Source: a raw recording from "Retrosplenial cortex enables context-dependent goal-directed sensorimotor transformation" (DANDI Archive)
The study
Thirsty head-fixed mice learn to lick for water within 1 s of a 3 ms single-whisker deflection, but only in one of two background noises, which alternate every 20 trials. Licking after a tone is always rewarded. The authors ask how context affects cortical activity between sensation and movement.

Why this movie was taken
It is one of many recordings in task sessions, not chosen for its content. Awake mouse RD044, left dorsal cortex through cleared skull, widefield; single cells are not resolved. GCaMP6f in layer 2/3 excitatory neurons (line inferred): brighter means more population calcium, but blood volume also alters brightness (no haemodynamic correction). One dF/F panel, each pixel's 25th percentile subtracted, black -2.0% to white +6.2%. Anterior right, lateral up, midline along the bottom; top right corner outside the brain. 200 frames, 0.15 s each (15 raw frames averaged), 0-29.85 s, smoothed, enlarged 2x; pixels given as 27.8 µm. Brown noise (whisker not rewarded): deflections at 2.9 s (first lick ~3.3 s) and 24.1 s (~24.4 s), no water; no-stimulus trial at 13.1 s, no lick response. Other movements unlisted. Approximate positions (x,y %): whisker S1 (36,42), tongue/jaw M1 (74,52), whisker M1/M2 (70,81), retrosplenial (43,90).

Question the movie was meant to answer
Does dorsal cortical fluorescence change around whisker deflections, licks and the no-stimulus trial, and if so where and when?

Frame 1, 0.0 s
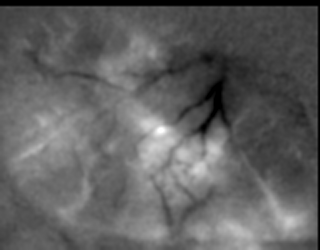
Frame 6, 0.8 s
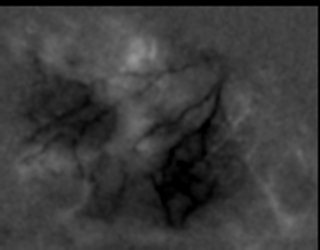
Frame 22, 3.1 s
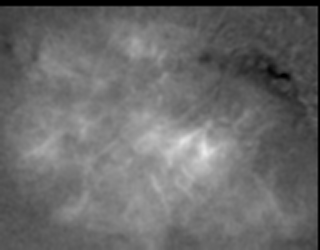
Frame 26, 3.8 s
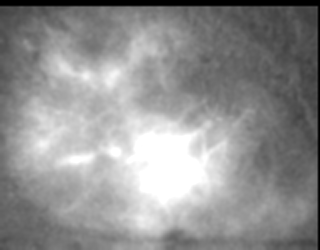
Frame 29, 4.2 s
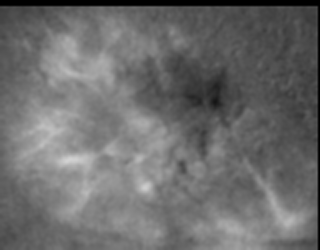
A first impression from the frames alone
Strong limb/trunk bouts recur about every 4 s, and both lick bouts fit this spacing. Seen: strong limb/trunk activity at about 0, 3.8, 8.2, 11.4, 16.2, 20.6, 24.6 and 28.1 s, so intervals of roughly 3-5 s with a mean near 4 s. The two lick bouts do not stand out in this sequence. Inference: a slow arousal, movement or respiratory-vasomotor cycle may pace this cortex. Touches at 2.9 and 24.1 s may then have fallen on a rising phase in which a false lick was more likely, whereas the no-stimulus trial at 13.1 s met a weak cycle. Caveat: there are only eight bouts, and weaker swells near 5.3, 13.8, 18.3, 26.9 and 29.6 s were left out.

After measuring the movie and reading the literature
Limb-cortex bouts track movement; four-second rhythm unproven
The limb and trunk part of this mouse's cortex brightens about every four seconds in one half-minute clip, but the spacing is not shown to be more regular than chance, the strongest bouts come with signs of movement, and the signal was flat rather than rising before the two touches that led to mistaken licks.

The tests that would decide the idea, a whole-session spectrum, pre-touch phase against false licks, and body or pupil video, cannot be run on 30 s clips. What can be run came out against the phase idea and did not establish the rhythm.

Limb and trunk cortex does brighten at the listed times: 7 of 7 peaks inside the clip are confirmed, the eighth is already falling at 0 s. The first lick bout is the largest; the second ranks third, behind an unlabelled one. The list is selective, since it leaves out a 5.25 s peak more prominent than its 28.05 s one. By rule-based choice, interval variability (CV 0.34) matches smooth random fluctuations (p=0.25). The 4.35 s autocorrelation peak gives p=0.038 against AR(1) but 0.12-0.21 against AR(2). Power is 100% for a strong 0.25 Hz rhythm and 23% for a weak one. A 4 s period repeats in 0 of 5 other movies, but the same mouse's other session has a 6.6 s peak (p=0.023, uncorrected), so some slow recurrence, not at 4 s, remains possible. Thirty seconds hold only seven cycles; frame averaging passes 2-4% of any beat that could fold to 0.25 Hz.

Before both touches the signal was flat and mid-level, so 0 of 2 fell on a rising phase; the slope before the no-stimulus trial was the same. Flatness fits a task that waits for 2-5 s without licks. Touch and catch trials also differ in stimulus, so three trials cannot isolate phase.

The better account is movement. Flicker strictly outside the brain is strong at 4 of 7 bouts, but two are lick bouts, leaving 2 of 5 unlabelled ones; 11.4 and 16.2 s are marginal and 28.05 s has none. With lick windows removed, flicker still leads limb brightness by one frame (r=0.59), and 5 of 6 movies show coupling. One of those is a GFP mouse, so the coupling is not calcium-specific. GFP troughs after licks are as deep as here, though RD055 has no trough. Blood volume therefore probably shapes the apparent cycle. Which movements occur, and the calcium share, are inferred, not shown.

Movement-driven spontaneous activity is established (PMC8802326), and slow limb-cortex phase before self-initiated actions is published (PMC9671502). The source paper reports pre-stimulus face posture differing before licks; passages read show no limb rhythm. Only the extension to false licks would be new, and this clip does not support it.

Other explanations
1. Slow arousal/respiratory/vasomotor rhythm near 0.25 Hz in this clip: for, top bin 0.233 Hz, listed CV 0.16, AR(1) p=0.038; against, AR(2) p=0.12-0.21, selected list, other session slower. ~12%. An irregular slow drive setting when the mouse moves is compatible with the best explanation.
2. Blood-volume swing alone: for, GFP swings SD 1.1-1.2% vs 1.7% here and one GFP mouse shows movement coupling; against, rise within ~0.3 s of touch and a peak 2-4 times the GFP peaks. ~10% for bright bouts; likely for much of the troughs.
3. Frame motion/focus alone: for, corner flicker at 4 of 7 bouts; against, 11.4 and 28.05 s lack clear flicker and the territory brightens as a compact patch. ~5%.
4. Pre-touch rising phase driving false licks: 0 of 2 touches support it; session-level test not possible here. ~3%.

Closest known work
Nearest: PMC9671502 (opened by keyword): widefield calcium in mice; limb cortex holds slow fluctuations (5 s sine fits; 0.3 Hz low-pass used in decoding) and self-initiated lever pulls fall on crest or rising phases; limb cortex most informative. Same: region, timescale, phase-action idea. Differs: many sessions, cue-free lever pulls, not touch-evoked false licks. Left as new: only the untested extension to false licks. PMC8802326 (opened): fidgeting drives much spontaneous neural and blood signal in head-fixed mice; same as the preferred explanation, a methods review. PMC12119086 (opened): GFP signal changes during behaviour match sensors through haemodynamic occlusion; mainly two-photon. PMC7758730 (opened): pre-stimulus 3-6 Hz power relates to Miss and False Alarm; much faster band. PMC11016285 and PMC10241512 seen as abstracts only, not opened.

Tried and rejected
Autocorrelation and band power vs AR(1)/AR(2) surrogates. Interval CV vs refractory process under three selections. Five ROI placements and injected-sine power check. Pre-event slope and level. Corner flicker with a wide ROI that touches the brain edge was replaced by a strict outside corner with lick windows removed; my earlier count of five of seven bouts fell to four. Clipping: white in frames 24-27 and 138, dark in 7-8, 41-44, 63, 147-151; affects amplitude more than timing. No duplicate frames. Processing: averaging 15 frames could fold a 6.4-6.9 or 13.1-13.6 Hz beat to ~0.25 Hz but passes only 2-4% of it; subtracting a fixed percentile cannot create timing (inference). Excerpting can: 30 s holds about seven cycles. Tests not possible here: whole-session spectrum, phase vs false licks, body/pupil video. Four searches found no direct match.

